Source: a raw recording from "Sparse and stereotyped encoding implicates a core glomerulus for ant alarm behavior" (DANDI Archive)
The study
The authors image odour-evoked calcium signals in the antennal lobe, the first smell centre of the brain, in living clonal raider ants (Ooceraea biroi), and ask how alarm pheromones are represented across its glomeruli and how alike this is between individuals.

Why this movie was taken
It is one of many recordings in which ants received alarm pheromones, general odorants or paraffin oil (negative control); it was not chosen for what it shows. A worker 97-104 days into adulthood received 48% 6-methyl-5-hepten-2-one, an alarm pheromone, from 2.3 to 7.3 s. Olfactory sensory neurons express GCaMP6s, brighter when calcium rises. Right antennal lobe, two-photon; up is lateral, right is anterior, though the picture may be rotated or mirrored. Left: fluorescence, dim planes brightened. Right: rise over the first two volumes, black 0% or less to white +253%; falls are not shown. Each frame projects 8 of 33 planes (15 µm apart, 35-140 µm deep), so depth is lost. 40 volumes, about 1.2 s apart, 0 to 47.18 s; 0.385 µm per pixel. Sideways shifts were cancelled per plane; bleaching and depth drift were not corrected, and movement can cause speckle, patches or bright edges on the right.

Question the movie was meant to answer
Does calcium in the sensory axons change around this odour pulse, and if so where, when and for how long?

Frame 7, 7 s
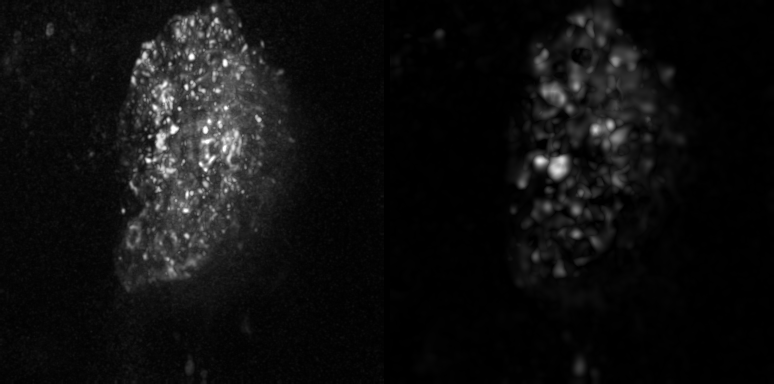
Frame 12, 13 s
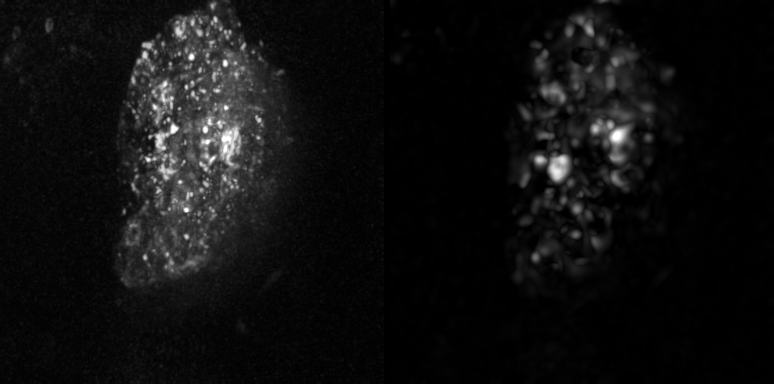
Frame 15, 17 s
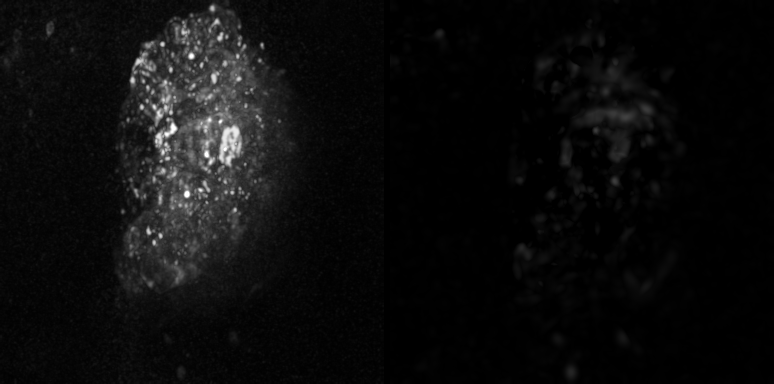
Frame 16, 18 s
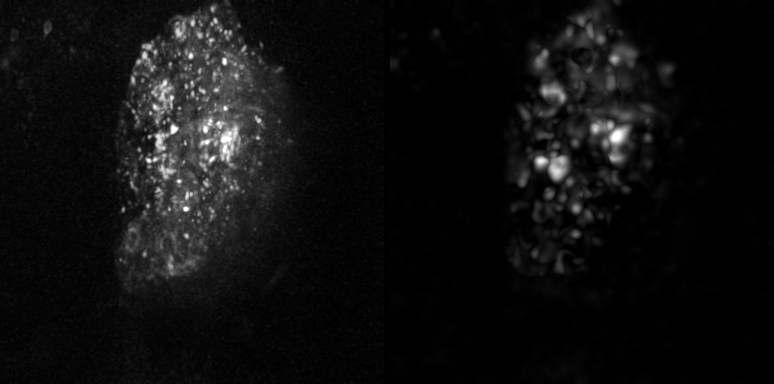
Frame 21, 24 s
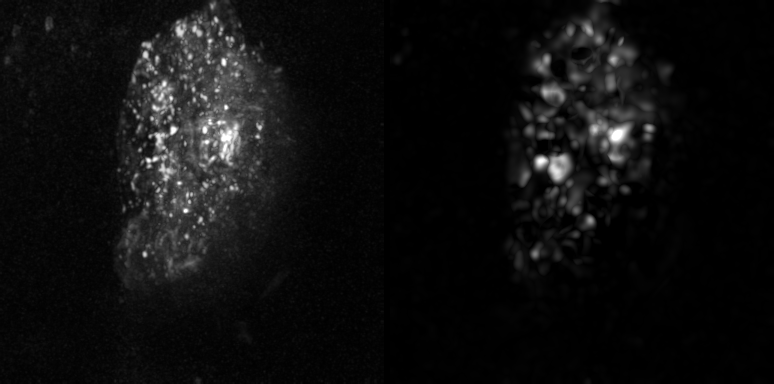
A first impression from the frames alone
One glomerulus brightens late and stays bright for tens of seconds after a 5 s alarm pheromone pulse. Seen: the loop shows little change through 6 s, a patch strengthens from 7 s, climbs to the map ceiling by 13 s and persists to 47 s. At 17 s nearly all other mapped rises vanish, yet the raw loop is conspicuously bright (about 40% above 1 s according to the notes). Established: GCaMP6s normally dims within seconds once firing stops. Inference: these sensory axons probably keep firing or keep calcium, because of lingering ketone, slow receptor kinetics, an offset response or weak calcium clearance. A similarly placed glomerulus reportedly brightened late in two other ants.

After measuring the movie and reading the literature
Slow, lasting alarm-odour response in ant smell centre
In five of five recordings from four clonal raider ants given a five-second puff of one alarm-pheromone ketone, a patch of sensory nerve endings near the middle of the smell centre brightened around or after the end of the puff and stayed bright for tens of seconds, but what makes it slow was not tested.

No paraffin oil movie, varied pulse, antennal odour measurement or spike recording was available, so what follows is a time course without a tested cause.

A brief smell should leave a brief trace in most sensory axons. In 5 of 5 ketone movies, from 4 ants, a glomerulus near the middle of the antennal lobe is slower: it reaches half its rise 9.7 to 14.5 s after the recording starts, when the pulse is over, and stays up for tens of seconds. In the long recording it falls to half at about 62 s.

In the main movie most of the response map is not activity. The tissue changed depth after the first volumes and briefly returned at 17 s, when most mapped rises vanish. Matching each late frame to its most similar early frame removes much of this. The loop is then 1.33-1.34 times brighter and exceeds every other patch of its size in 19 of 19 late frames; none of 438 other patches has its slow time course. The rise is real, though nearer 40-50% than +253%.

Some measurements go against a clean story. Uncorrected for general dimming, the loop ends only 7% up, and one of seven chosen frame pairs failed. The late match is poor (0.55). Among the four other ketone movies, two clearly repeat the result, one does so in part, and in rec_15992496 the loop beats all other patches in only 1 of 19 matched frames and 6 of 402 other patches look equally slow. The isopropanol movie, the only negative, shows nothing like it, but the loop may lie outside its sampled planes. With 8 of 33 planes projected, amplitude and onset are approximate.

In 2 of the 4 ants other sites in the same trial rise to half by 5-7 s and fall to half by 16-24 s while the loop lags and outlasts them. Lingering odour alone fits that poorly, since a merely more sensitive channel should start earlier. The olfactometer explains part of the delay. An offset response remains possible.

I infer slow receptor or calcium kinetics. The nearest paper opened, PMC4735300, shows fly receptors held active for minutes by particular odorants; new here are the ant, the alarm ketone and the delayed rise. Axonal calcium may also persist while firing adapts (PMC6581506). The source article could not be opened and probably plots time courses of such glomeruli. This is a likely real, new case of a known kind.

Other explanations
1. Depth drift: explains most other mapped rises. For the loop in main it is opposed by 19 of 19 depth-matched late frames above all other patches, though ten of these are poorly matched (0.55). Not firmly excluded for rec_15992496, where 6 of 402 other patches meet the same slow criterion. About 7% for main.

2. Lingering ketone: no odour measurement. Against as sole cause: fast sites fade in the same trial in 2 of 2 movies where they could be timed, and a merely more sensitive channel should rise earlier. The 3% ant persists as long, but n = 1 and a different ant. About 25%.

3. Offset response: half-rise 9.7-14.5 s comes after odour end in 5 of 5; the earliest rise in main, at frames 6-7, is within depth error. Not excluded, about 15%.

4. Olfactometer delay: the lab's later methods treat frames 1-5 as baseline and 9-14 as peak, so some delay is ordinary. It cannot give two time courses in one trial.

5. Bleaching correction: the uncorrected loop in main ends at +7% and in rec_15992496 at about -8%, but stays +26% in rec_16002693 and +54% in rec_15996621.

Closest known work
Nearest, PMC4735300 (opened, passages): in Drosophila, particular odorants keep particular receptors firing for minutes after 0.5 s pulses, while other receptors for the same odorant stop. Same: odorant- and receptor-specific persistence. Differs: spikes, prompt phasic onset, not a pheromone. Left as new: an ant, an alarm-pheromone ketone, a delayed rise, and axonal calcium at a similar place in 4 ants.

PMC11265976 (opened): same lab and method; PGb response to 3-hexanone declines more slowly in old ants. Differs: other ketone; no late onset or tens-of-seconds persistence in the passages read.

PMC5960692 (opened, passages): fly ORN axon calcium sorted into on, off and prolonged. Differs: 10 s odour, persistence studied over seconds.

PMC6581506 (opened, passages): ORN axonal calcium sustained while firing adapts. Differs: odour still present.

PMC2841603 (not opened): calcium imaging in Camponotus.

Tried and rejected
- +253% map value as amplitude: rejected, baseline depth differs.
- Loss of mapped rises at 17 s as a neural event: rejected, the tissue returned to near its baseline depth.
- Doublet as a responder: rejected by eye only, because a similar patch appears under isopropanol.
- Isopropanol as a strong negative: weakened. No ratio above 1.01 within 15 px of the site at 10-20 s; 1.23 at 36-47 s, when similarity is 0.42 and other patches reach 1.66. The loop is hard to see there, so it may lie out of the sampled planes.
- Carry-over from an earlier trial: rec_15997446 starts bright and ends 16% below baseline; trial order unknown, and bleaching or clipping (10% of loop pixels at frame 1) could do it. Left open.
- Projection or excerpting: 8 of 33 planes at 15 µm can miss or swap parts of a glomerulus, and rec_15997446 keeps one volume in three, so its onset is coarse. Projection alone should not make the same time course in four ants, but amplitude and onset are uncertain.

